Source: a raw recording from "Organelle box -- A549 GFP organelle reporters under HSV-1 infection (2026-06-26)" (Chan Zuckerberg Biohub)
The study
Live A549 human lung adenocarcinoma cells, each well carrying one GFP-tagged organelle marker, were left uninfected or infected with mCherry-tagged herpes simplex virus 1 (HSV-1) at MOI 3 and imaged on a spinning-disk confocal every 3 h.

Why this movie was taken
It is one of 32 infected fields (wells B5, C5) filmed with the G3BP1 marker; 9 uninfected fields (well A5) are the control. Nobody chose it for what it shows. Four panels show one field. Top left: GFP-tagged G3BP1, a marker for stress granules, as a maximum projection that may not span the whole cell depth. Top right: label-free phase, reconstructed from brightfield, one plane. Bottom left: viral mCherry, which fills infected cells, one plane. Bottom right: Hoechst (DNA), one plane. There are 7 frames, at 0, 3, 6, 9, 12, 15 and 18 h after virus was added; scale 0.352 µm per pixel. Fluorescence is reduced in size and shown at gamma 0.7 with fixed contrast; the brightest parts can saturate. Bleaching, drift and focus are not corrected. Cells can move, divide or detach unseen between frames, and fields of one well may overlap.

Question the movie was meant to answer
After HSV-1 is added, do the G3BP1 signal, cell shape, nuclei and viral mCherry change over 18 h, and if so when and in which cells?

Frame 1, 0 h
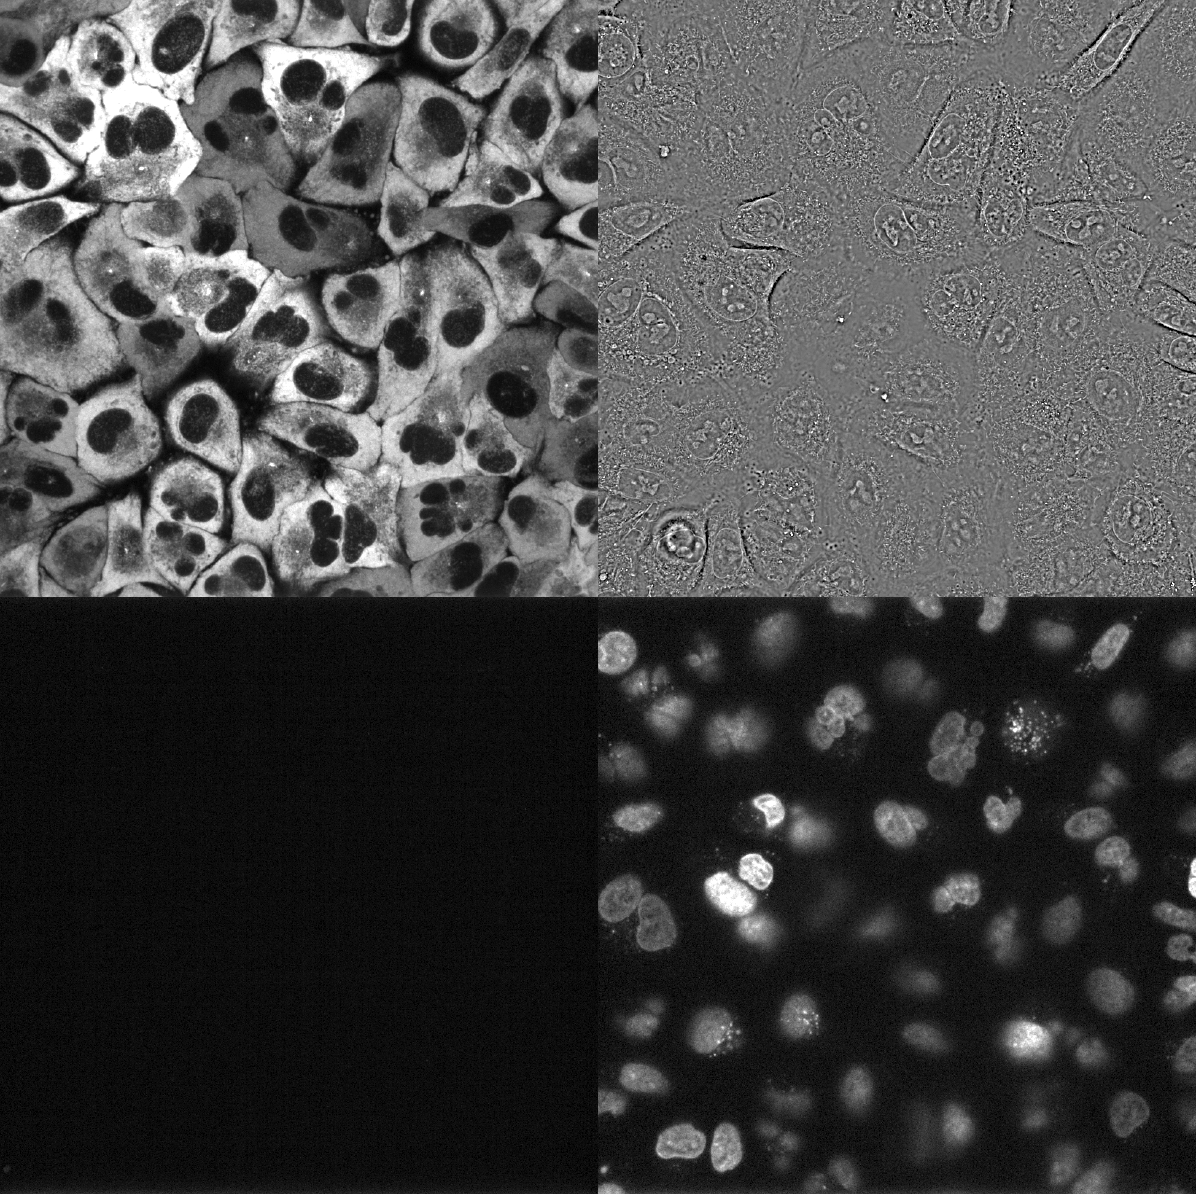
A549 cells, derived from lung epithelium, form a nearly confluent sheet here, and G3BP1 is spread through their cytosol and largely excluded from nuclei, as expected while translation is running. In other work, when translation initiation stalls, for instance after PKR senses double-stranded RNA and eIF2α is phosphorylated, G3BP1 binds the released mRNA and condenses into stress granules. HSV-1 counters this: ICP34.5 restores eIF2α activity, Us11 restrains PKR, and vhs degrades mRNA. The experiment therefore asks whether infected cells form granules, keep G3BP1 dispersed, or lose it as the infection proceeds.

At 0 h no cell shows detectable viral mCherry, so viral expression has not yet become visible; virus may already be attached or entering. Most cells are flat and attached, with nucleoli visible in phase. A few cells hold one or two small G3BP1 spots beside the nucleus, but none has the many scattered foci typical of a stress-granule response. Reporter level varies widely between neighbours, probably from unequal expression.

Many cells already have lobed or multiple nuclei, probably from earlier faulty divisions, and a few nuclei are unusually Hoechst-bright, one of them crescent-shaped. Some cells also carry Hoechst-positive specks of unknown origin. These abnormalities predate visible infection, so later nuclear changes must be judged against them.

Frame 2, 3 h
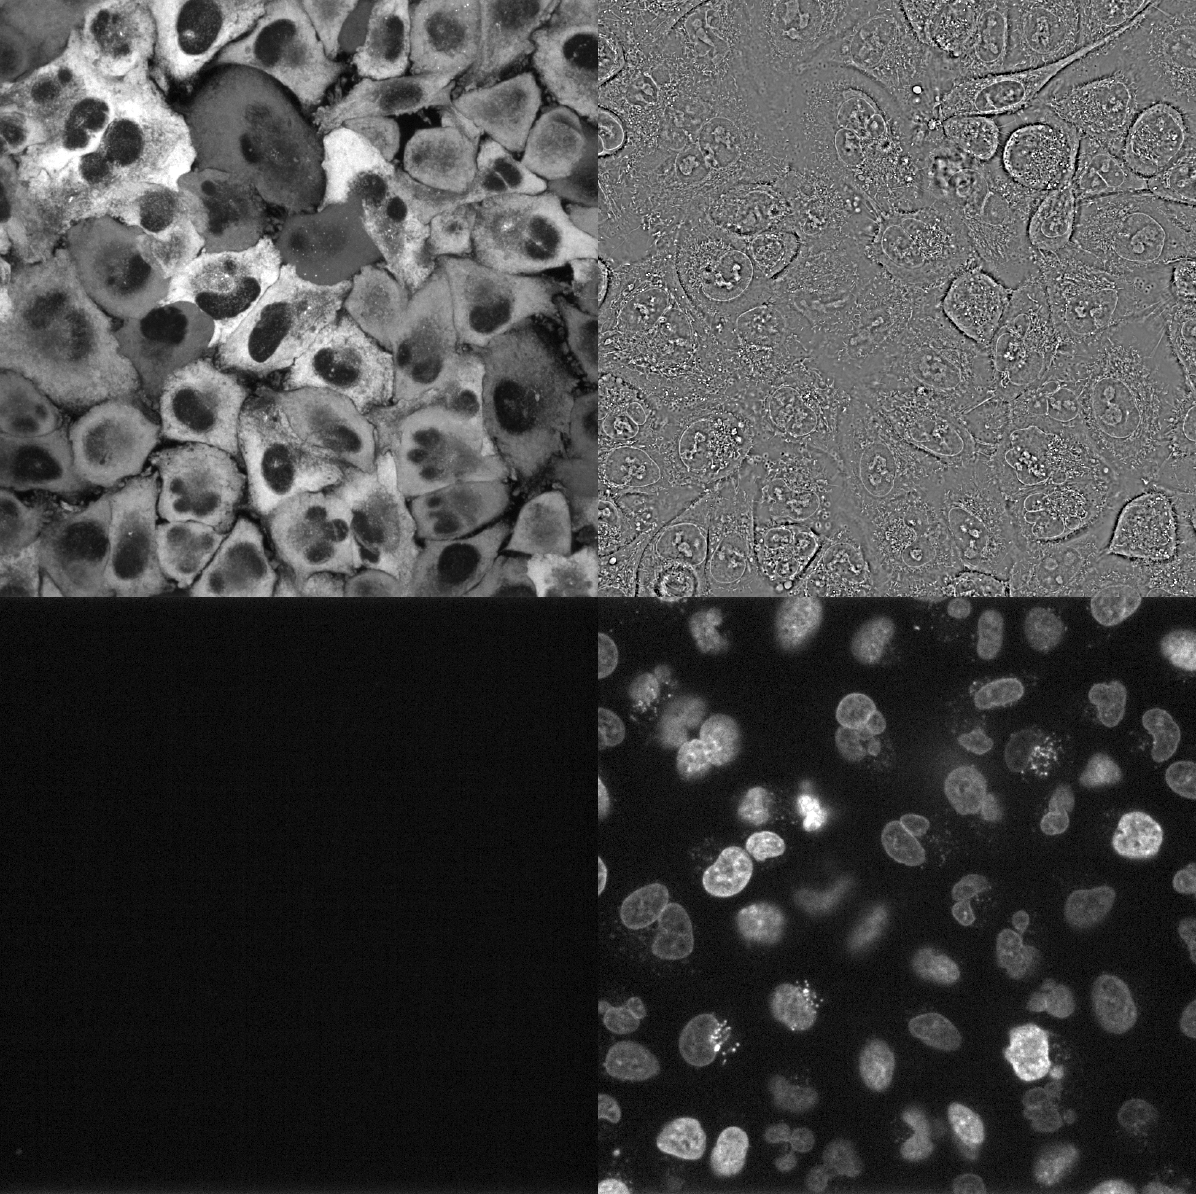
The cells keep G3BP1 dispersed through the cytosol 3 h after virus was added, so there is no sign of widespread stress-granule assembly. A few cells hold small spots, including a weakly expressing cell in the upper middle, but these are sparse and resemble those at 0 h. Viral mCherry is still undetectable. In other work HSV-1 entry and immediate-early expression fit within this window, so infection may be under way before enough reporter has been made and matured; this field cannot show which cells are infected.

The sheet has begun to contract: neighbours shift and change shape, with ragged margins and small gaps at some borders, and several cells, most of them in the upper right, round up sharply in phase. Uninfected fields show no such contraction over the same 3 h and instead spread into free space, so an early effect of virus or inoculum is likelier than ordinary migration. G3BP1 exclusion from many nuclei looks weaker, but Hoechst is also sharper, so a changed focal position or cytosol overlying the nucleus is likelier than nuclear entry. The Hoechst-bright crescent nucleus is now probably the irregular bright clump nearby, perhaps a dying cell.

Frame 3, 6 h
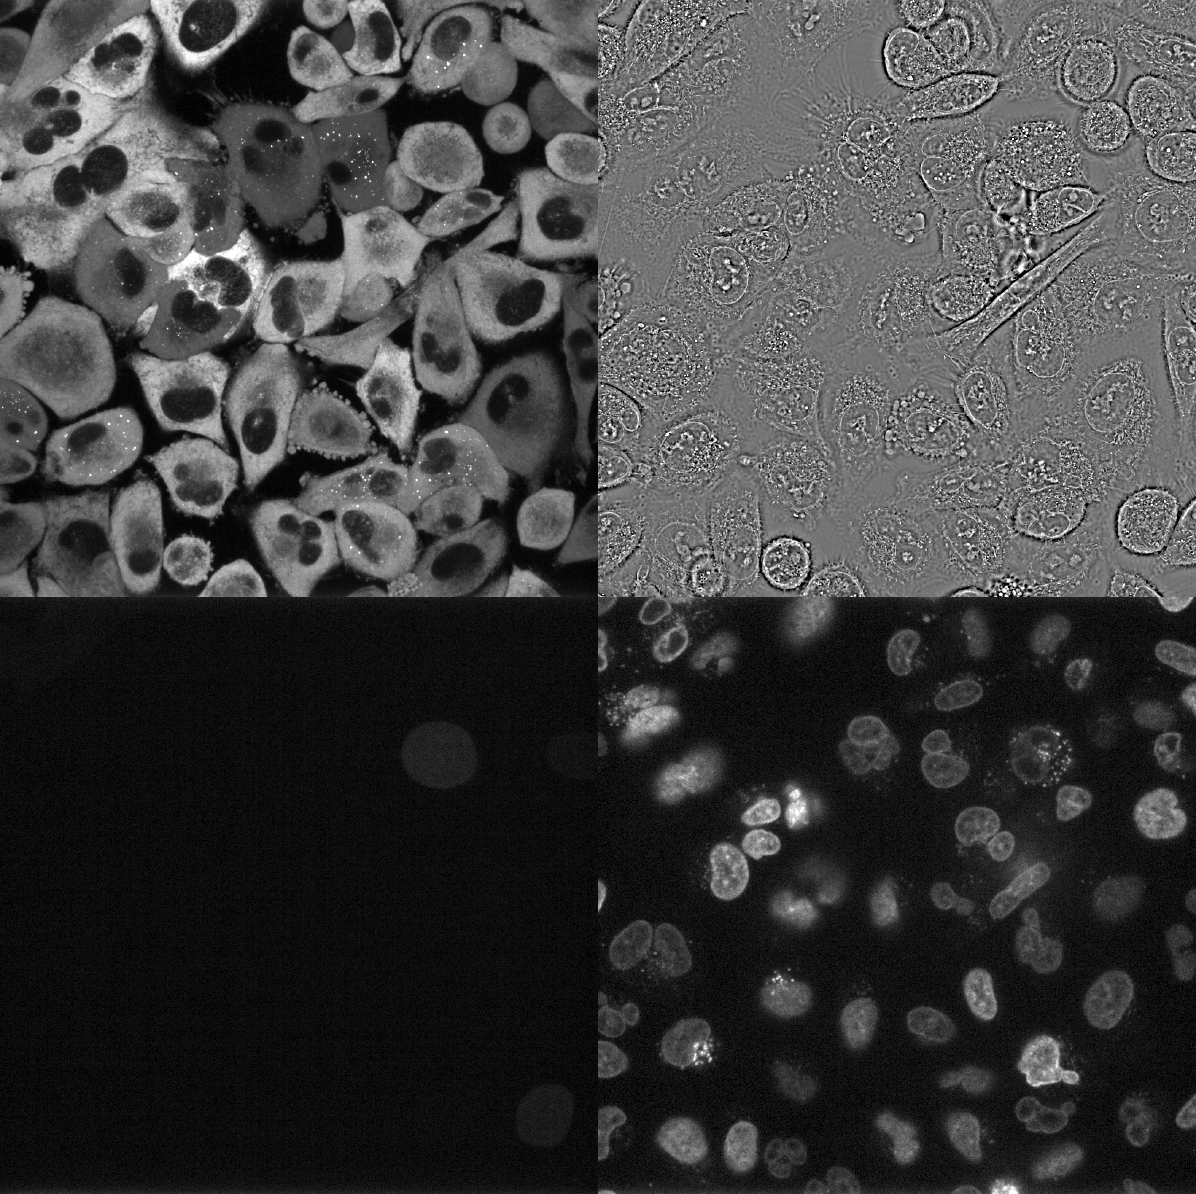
Infection becomes visible between 3 and 6 h: three rounded or polygonal cells now hold faint viral mCherry, and a broad, flat cell in the upper-left corner is just above background. The three compact cells were already contracted at 3 h, so shape change preceded visible reporter in them. The wider sheet has also pulled apart, with gaps, retraction fibres, rounded cells and some beaded or blebbed margins. Weakened adhesion and cytoskeletal tension would explain this, and uninfected fields spread instead over the same hours, which makes infection the probable cause.

These first positives have also begun to remodel their nuclei: Hoechst is concentrated at the rim around darker interiors, fitting chromatin displaced by viral replication compartments, as described by 4–8 h in other HSV-1-infected cells (PMC6832731).

Separately, roughly nine cells have assembled scattered G3BP1 foci, typical of stress granules. Weak and moderate expressers both do so, so high reporter level alone is not the cause. None has detectable mCherry, while the mCherry-positive cells keep G3BP1 dispersed. Perhaps PKR-driven translational arrest forms granules and limits reporter synthesis, while viral countermeasures prevent them elsewhere; granule-bearing cells could equally be uninfected. Several of the brightest expressers have dimmed.

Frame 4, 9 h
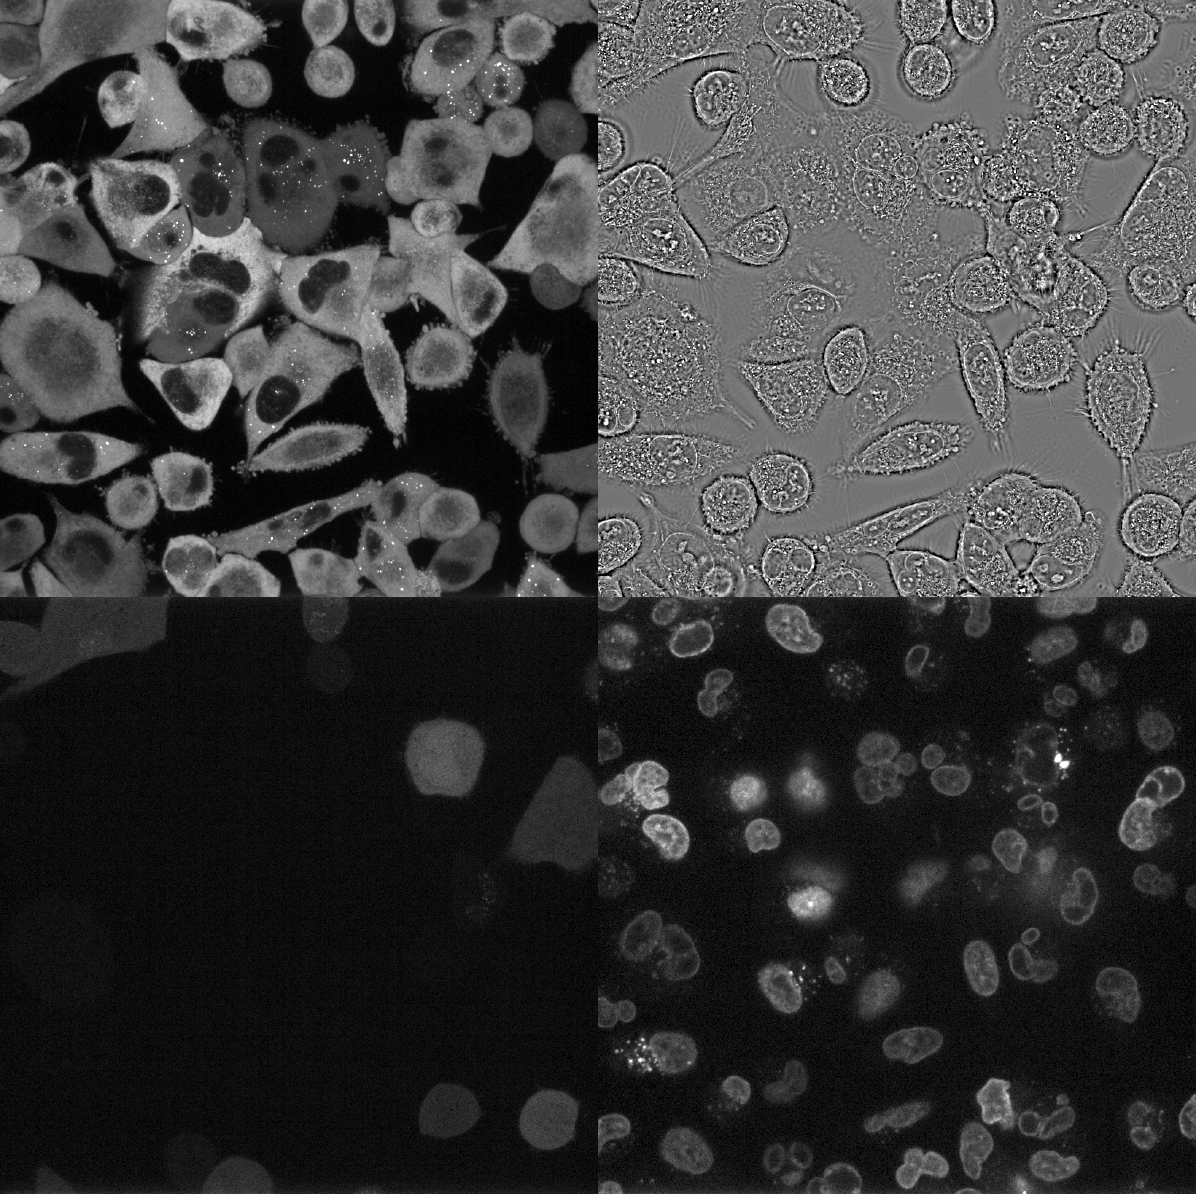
The infected cells are moving into stronger viral expression, and more cells are joining them. The two clearest cells at 6 h are about five times brighter, and roughly fifteen now show mCherry, a few only just above background. In the clearest of them G3BP1 remains mostly dispersed.

Stress granules have persisted and spread: about a dozen cells hold scattered foci, including neighbouring weak expressers, one of which had far fewer foci at 6 h. None shows clear mCherry. This strengthens the inverse link between granules and viral expression, consistent with translational arrest limiting the reporter or viral countermeasures preventing granules, but whether the granule-bearing cells are infected remains unknown.

The sheet has opened further into spindle-shaped and rounded, spiky cells, presumably as adhesion fails. Many rounded cells lack mCherry, while the flat upper-left cell has it strongly and a broad, flat binucleate cell faintly, so shape is a poor guide to how far infection has gone. Several positives have rim-enhanced Hoechst, consistent with chromatin displaced by viral replication, and two hold fine mCherry puncta beside the nucleus.

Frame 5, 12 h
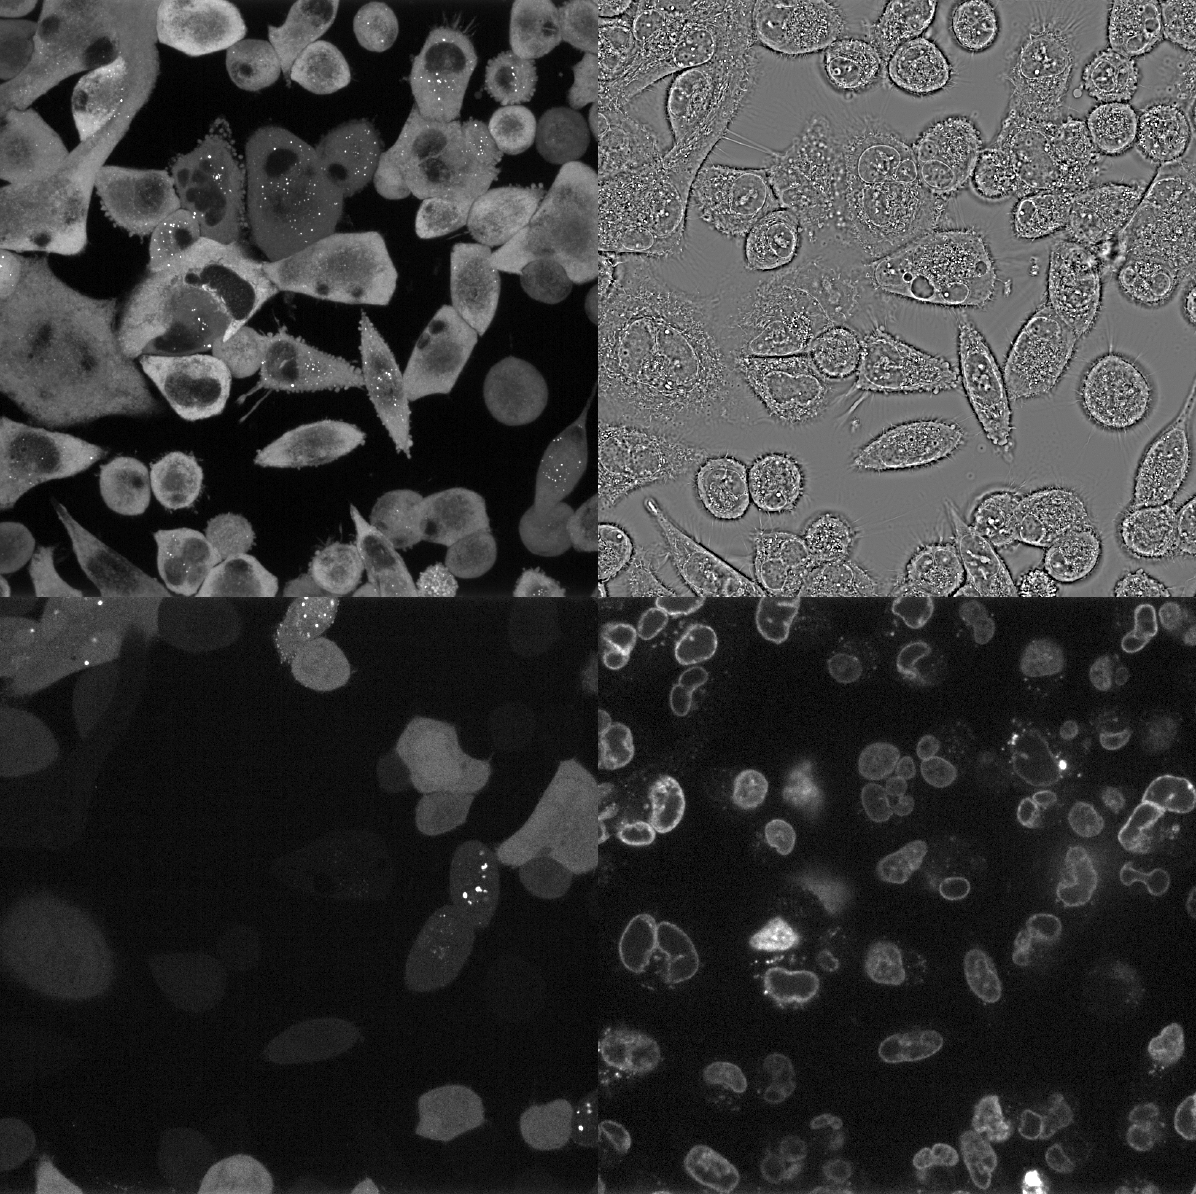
Infection is entering a phase of strong, widespread viral expression: nearly forty cells now contain some mCherry, more than twenty-five of them clearly, most earlier positives are brighter, and flat, spindle-shaped and compact cells have joined them. Unequal timing probably reflects differences in viral dose or cell state, with secondary spread possible. Several positives also hold bright mCherry puncta, perhaps assembly sites or lysosomal reporter, which have no matching G3BP1 foci.

Stress granules persist in about a dozen cells and are more conspicuous in one thin spindle cell; nearly all of these cells still lack clear mCherry. Positive cells mostly keep G3BP1 dispersed, so the inverse link has survived a more than twofold rise in infected cells. In several, G3BP1 now covers the nuclear region, through entry or overlying cytosol as cells thicken.

At the upper left, a fan-shaped cell and a separate cluster below it at 9 h have become one curved body with even G3BP1 and uniform faint mCherry, an early hint of cell–cell fusion, though close overlap is possible.

Nuclear remodelling is more widespread: the broad, flat binucleate cell, barely positive at 9 h, now has clear mCherry and hollow nuclei with sharp Hoechst rims, fitting chromatin pushed outward by viral replication compartments, although focus still contributes.

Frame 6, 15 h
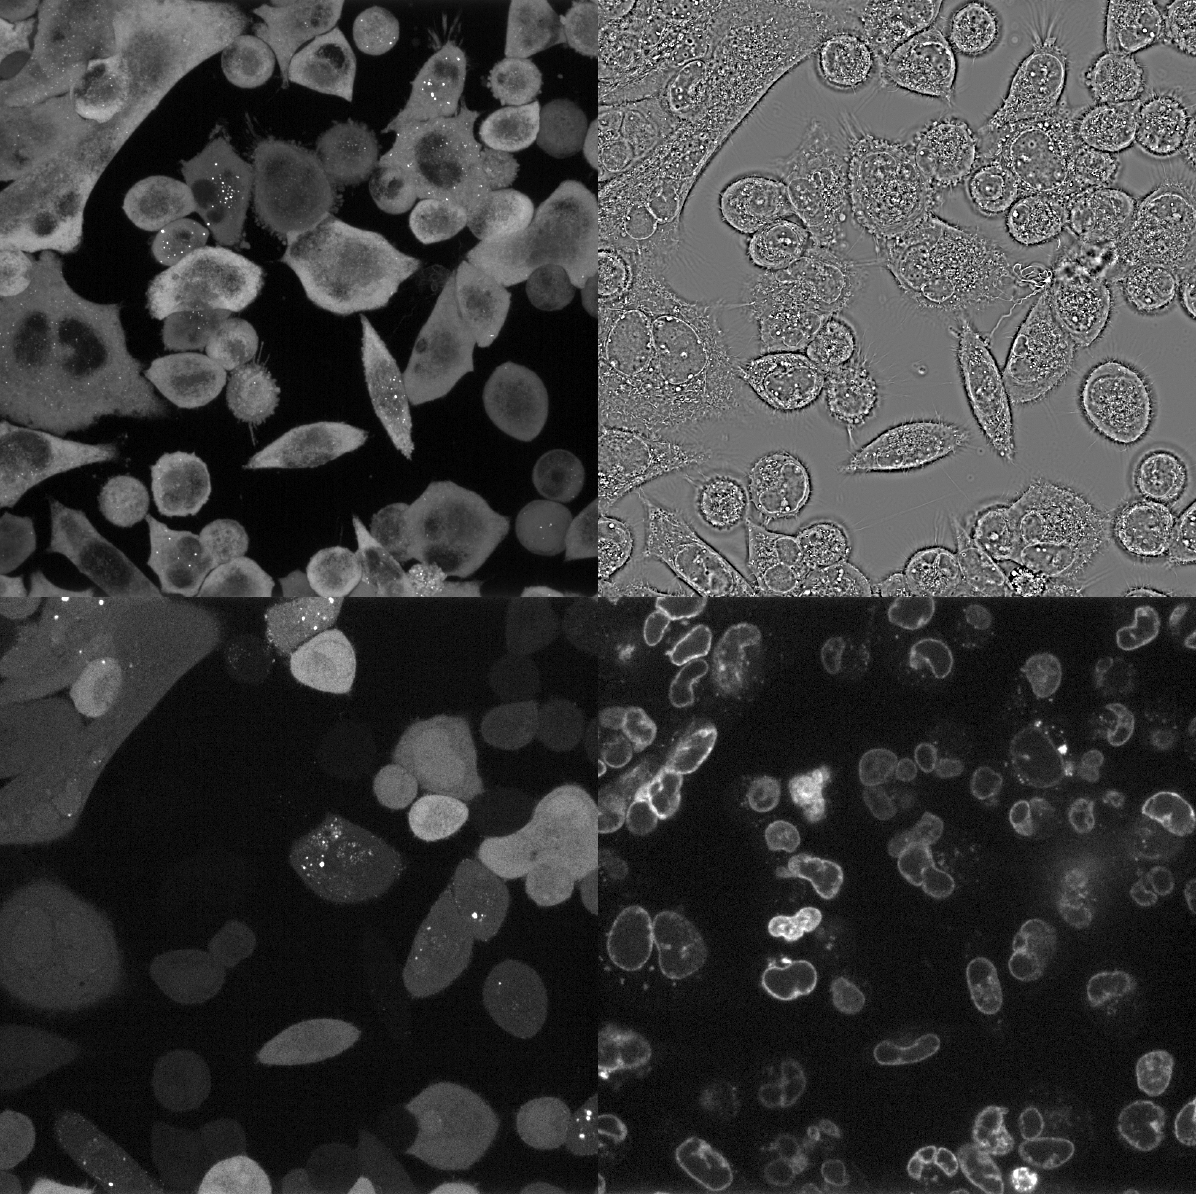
Infection is in its expansion phase: viral mCherry rises in most earlier positives and becomes clear in roughly a dozen more cells, so about forty-five now carry it, some forty of them clearly. One large cell in the centre, barely positive at 12 h, has gained many mCherry puncta, again without matching G3BP1 foci. In the upper left, the long curved body has risen about ninefold to nearly match its flat neighbours, so mCherry now fills a broad sheet with clustered nuclei; virus-driven fusion, or rapid expression in adjoining, overlapping cells, could explain this.

Some stress granules are dissolving. The large weak expresser has lost most foci and contracted while its mCherry stays close to background; its spiky neighbour has lost most foci on rounding and is now faintly mCherry-positive. Translation may have resumed, or mRNA or G3BP1 availability may have changed. Foci persist elsewhere, including within an mCherry-positive cluster where overlap limits assignment, and small ones are appearing in the strongly mCherry-positive flat upper-left cell, so the inverse link is weakening.

The flat binucleate cell again excludes G3BP1 from its nuclei, favouring overlying cytosol over nuclear entry at 12 h; its nuclei remain Hoechst-rimmed.

